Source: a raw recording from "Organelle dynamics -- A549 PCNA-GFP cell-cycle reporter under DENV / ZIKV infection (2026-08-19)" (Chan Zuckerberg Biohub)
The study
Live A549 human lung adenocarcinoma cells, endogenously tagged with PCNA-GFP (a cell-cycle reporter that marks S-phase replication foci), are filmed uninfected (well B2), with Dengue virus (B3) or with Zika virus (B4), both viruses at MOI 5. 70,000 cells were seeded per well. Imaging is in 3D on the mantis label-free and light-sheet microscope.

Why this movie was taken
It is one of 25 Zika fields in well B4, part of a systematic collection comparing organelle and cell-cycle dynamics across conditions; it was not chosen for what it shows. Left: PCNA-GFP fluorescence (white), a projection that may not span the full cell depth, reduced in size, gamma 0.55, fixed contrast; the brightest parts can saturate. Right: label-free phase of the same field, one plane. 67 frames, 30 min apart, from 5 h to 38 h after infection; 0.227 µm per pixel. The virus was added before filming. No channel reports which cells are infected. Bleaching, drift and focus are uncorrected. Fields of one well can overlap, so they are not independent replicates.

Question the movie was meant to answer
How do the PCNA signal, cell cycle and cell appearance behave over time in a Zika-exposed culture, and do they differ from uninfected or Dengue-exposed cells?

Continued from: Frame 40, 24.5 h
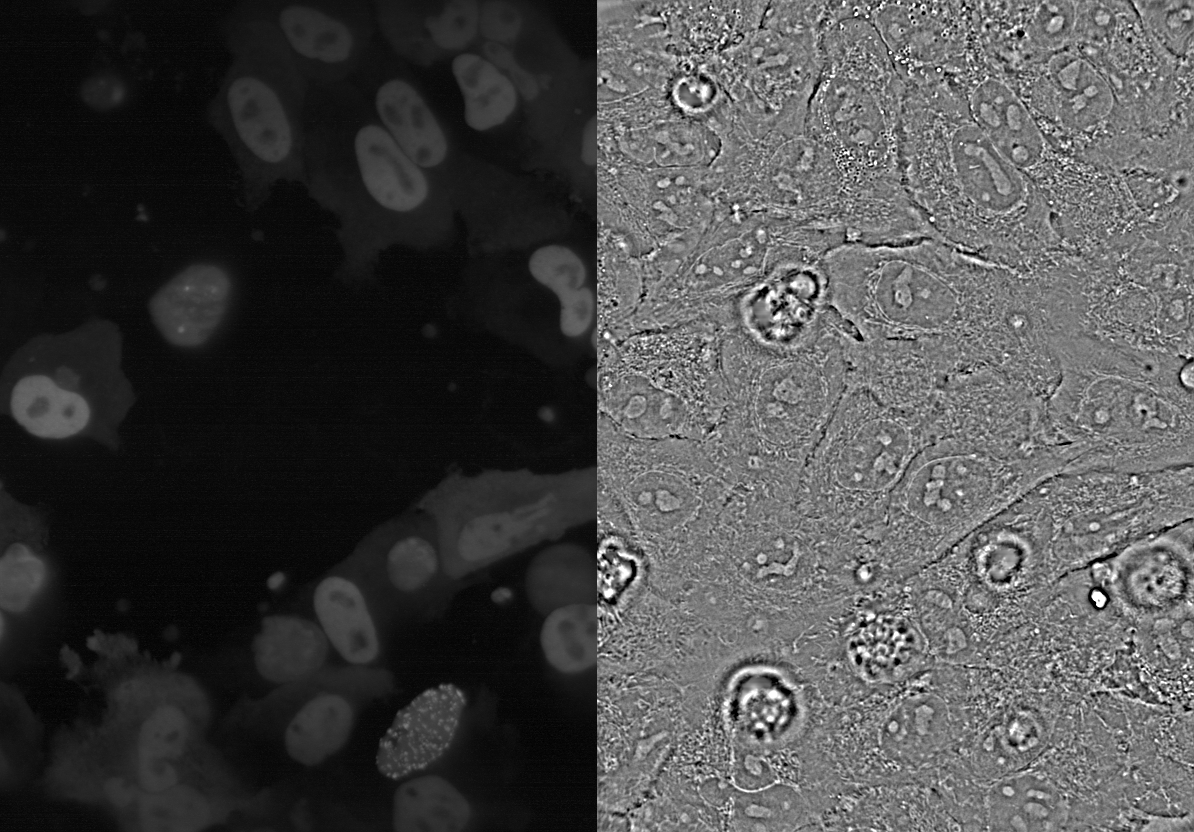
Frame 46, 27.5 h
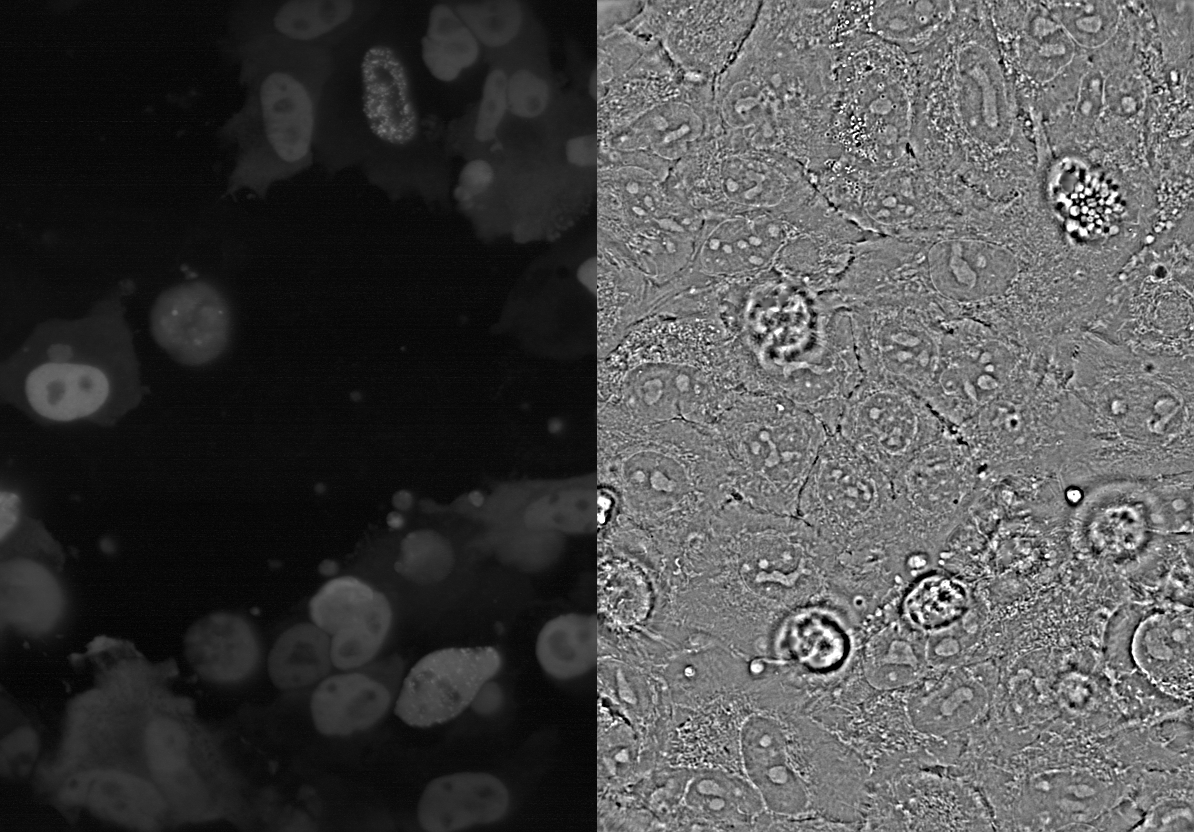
Replication and division continue in this Zika-exposed culture as more cells die. The elongated nucleus lost nearly all its sharp PCNA foci between 24.5 and 25 h, about 12 h after S entry. It stayed bright, with nucleolar gaps and a new tapered end, so its clamps probably unloaded as S phase finished. Its S phase was not long for these cells: several nuclei in uninfected fields of this experiment held foci for 15–18 h. Fine grains visible at 27.5 h mean that residual replication or replication stress is not excluded.

An upper nucleus with an elongated nucleolus was smooth at 26.5 h, finely focal at 27 h and strongly focal by 27.5 h, as in S entry. The cell touching it on the right broke up over 26.5–27 h and by 27.5 h is a blistered, vesicle-filled mass, as in the earlier apoptosis-like deaths.

Two central reporter-poor cells completed mitosis: one appeared to be in anaphase at 25.5 h, while its neighbour rounded by 26 h, separated its chromosomes by 26.5 h and flattened by 27.5 h. Deaths therefore coexist with prompt division, and infection remains unmarked.

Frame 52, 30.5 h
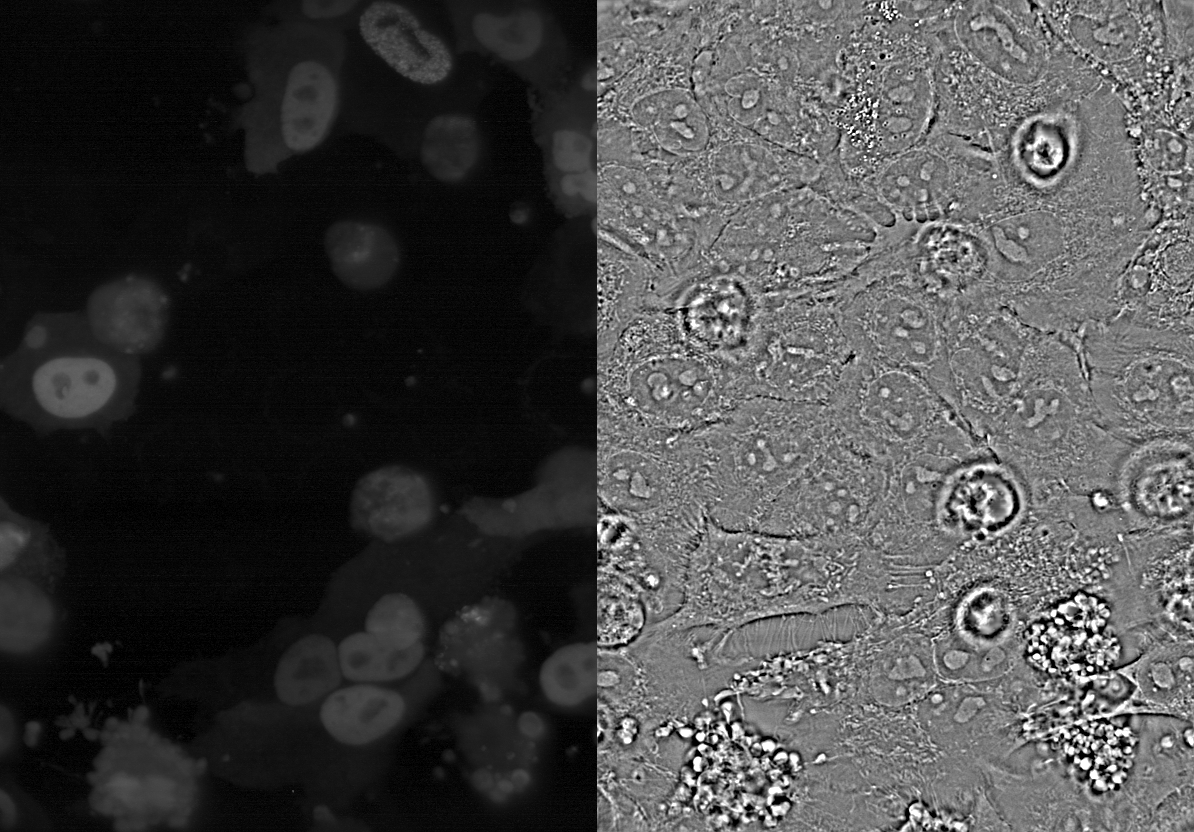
Death accelerates in this Zika-exposed culture, and it now takes the cell with the elongated nucleus. Its PCNA stayed grainy and bright, without mitotic dispersal, until 29.5 h. By 30 h it had broken into blebs holding small PCNA fragments, as a cell just below collapsed alongside it. The ruffled cell at the bottom left still spread with visible nuclei at 30 h, but by 30.5 h it is a blistered mass. Such abrupt, blebbing collapse fits apoptosis-like death. The grains persisted for over 4 h after the sharp foci went, so unfinished replication or repair may have held this cell in G2, although stress before death could give the same picture.

Zika cytopathic effect is a plausible shared cause of these neighbouring deaths, but infection is unmarked and light damage is not excluded. The upper-right collapsed cell has condensed to a compact body without respreading.

The upper nucleus still carries dense foci, so it is replicating at least 3.5 h after they appeared. Division also continues: a large reporter-poor cell in the lower left of the field lost its nucleoli by 30 h, as in prophase. By 30.5 h it has retracted on taut fibres around condensed chromosomes.

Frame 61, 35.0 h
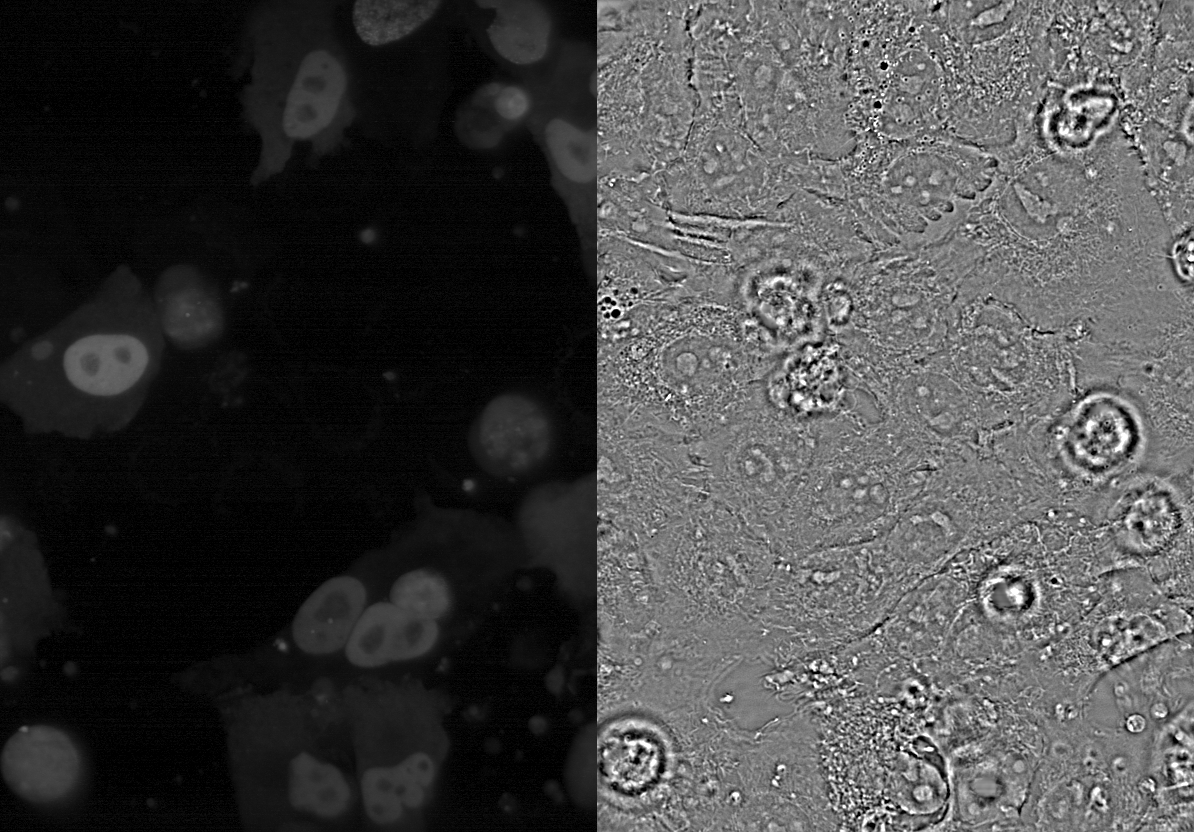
Cell death continues in this Zika-exposed culture while at least one cell completes division. The reporter-poor cell that entered mitosis at 30.5 h still holds condensed chromosomes at 31 h; by 31.5 h it has flattened into two lobes meeting at a bright spot, probably the midbody. Elsewhere, cells that collapsed earlier move from blebbing to compaction. The blistered bottom-left cell becomes a smooth sphere by 32 h that keeps its PCNA through 35 h, so its membrane has probably not fully ruptured. The paired bodies at the lower right also condense, then leave their site between 33 and 33.5 h, consistent with detachment. Another reporter-poor cell left of centre collapses into blebs by 33 h and contracts without dividing.

Near the bottom, one smooth oval nucleus grows notched and lobed from about 32 h, while granular material becomes prominent in the cytoplasm there. By 35 h a neighbour also has a deeply indented nucleus. Expanded ER or Zika replication membranes could be pressing on the nuclei, but early apoptosis or mechanical crowding remain alternatives.

The upper nucleus, now partly outside the field, still holds fine foci after 8 h. Other labelled nuclei stay smooth and none enters mitosis; slowed cycling is possible but unproven in so few cells.

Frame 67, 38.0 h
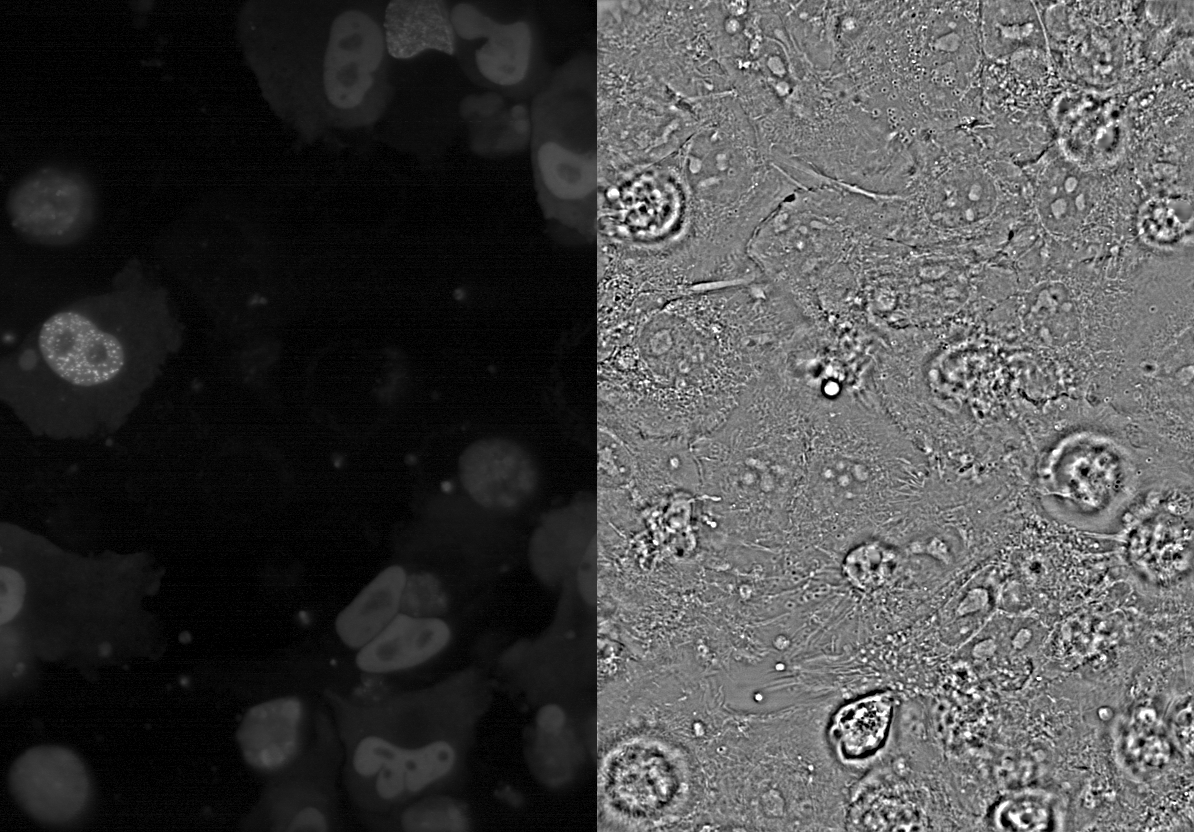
Cell death intensifies in this Zika-exposed culture, yet surviving cells still start DNA replication and divide. The left-edge nucleus is smooth through 37 h, then fills with bright PCNA foci by 37.5 h and keeps them at 38 h. It appears to be a daughter of the lobed cell that divided near 8 h, so this would be S entry after a G1 of almost 30 h, although such abrupt, strong foci could also mark replication stress or repair. A reporter-poor cell in the upper right retracts on taut fibres around condensed chromosomes at 36 h, splits by 36.5 h and leaves flat daughters with re-formed nuclei by 37–37.5 h.

Near the bottom, the left of the two indented nuclei belonged to a granular cell that blebs by 35.5 h and then contracts into a compact body retaining PCNA. This links the nuclear deformation to impending death in one cell, but its flat neighbour survives with an even more lobed nucleus. An upper-right nucleus is now C-shaped too. At least three reporter-poor cells collapse over 35.5–36 h without dividing, consistent with Zika cytopathic effect, although infection remains unmarked.

The upper nucleus is still focal after 11 h. That is not long for these cells, since uninfected nuclei in this experiment held foci for 15–18 h, so stalling is not shown.

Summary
PCNA clamps gather where DNA is replicating, return to the free pool as S phase ends, and spread through the cell when the nuclear envelope breaks down. At 5 h about half of the labelled nuclei were replicating. Individual cells moved from fine foci, through rim patterns, to coarse heterochromatic foci (about 12–15.5 h) and then smooth G2 nuclei. Mitoses usually finished within 1–2 h, often with blebbing that resolved as daughters respread, and a cluster of cells reached mitosis near 18 h. A cell that entered mitosis at 12 h never recovered and probably detached by 18–19 h; the first clear interphase death came at 13.5–14 h, in a cell with loaded late-S foci. From 20 h deaths recurred near the bottom left, and from 27 h they became more widespread. Cells collapsed abruptly into blebs, then compacted without dividing. From about 17 h one labelled nucleus, later two, carried foci at any time. Reporter-poor cells still divided at 24–27 h, 30.5–31.5 h and 36–37 h. At 38 h two nuclei held foci among many collapsed bodies.

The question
Early cycling in this Zika-exposed field was orderly (5–19.5 h), so there was no general early block to S entry, S exit or mitosis. Later, deaths accumulated and focal nuclei became scarce; the 5, 11, 24.5 and 38 h frames show this best. In phase, rough, raised cells (collapsed or rounded) covered about 2% of this field at 5 h and 10% at 31 h. They reached 12% in a second Zika field and 18% in a Dengue field, but stayed below 2% after 21 h in three uninfected fields. Late cell loss therefore goes with virus exposure in these fields, and looked at least as strong with Dengue, though infection is unmarked and each condition is one well. The loss of replication is less clear. Between 18 and 35 h one nucleus in view began S phase here, against 5–8 in each uninfected field and 2 in the Dengue field, but 13 in the second Zika field. A general Zika block to S entry is not shown. The first death may be unrelated to the virus.

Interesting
1. One mitosis seemed to hand on a lethal fault. A cell with a hooked nucleus divided at 18–18.5 h; its daughters formed nuclei but had not concentrated PCNA in them at 21 h, and both probably died by 23.5 h (moderate confidence in the lineage, low in a viral cause). A nuclear-import reporter with lamin and viral-antigen staining, against mock, would test it.

2. Nuclei became hooked, C-shaped or lobed, at least some beside granular cytoplasm, and some such cells died. One was bean-shaped by 8 h, early for viral membranes, and a neighbour survived with a lobed nucleus (shape change fairly sure, viral cause low). An ER marker with NS3 or dsRNA staining, plus electron microscopy, would test it.

3. Collapsed cells kept PCNA for hours, the central one for at least 10 h. Their membranes may stay largely closed, favouring apoptosis over early lysis (moderate confidence, because bound PCNA could also remain). Live propidium iodide, a caspase-3/7 reporter and caspase inhibition would separate these.

The S phases seen here, 12 h in the elongated nucleus and at least 11 h in the upper one, were not unusually long, since uninfected nuclei held foci for 15–18 h.

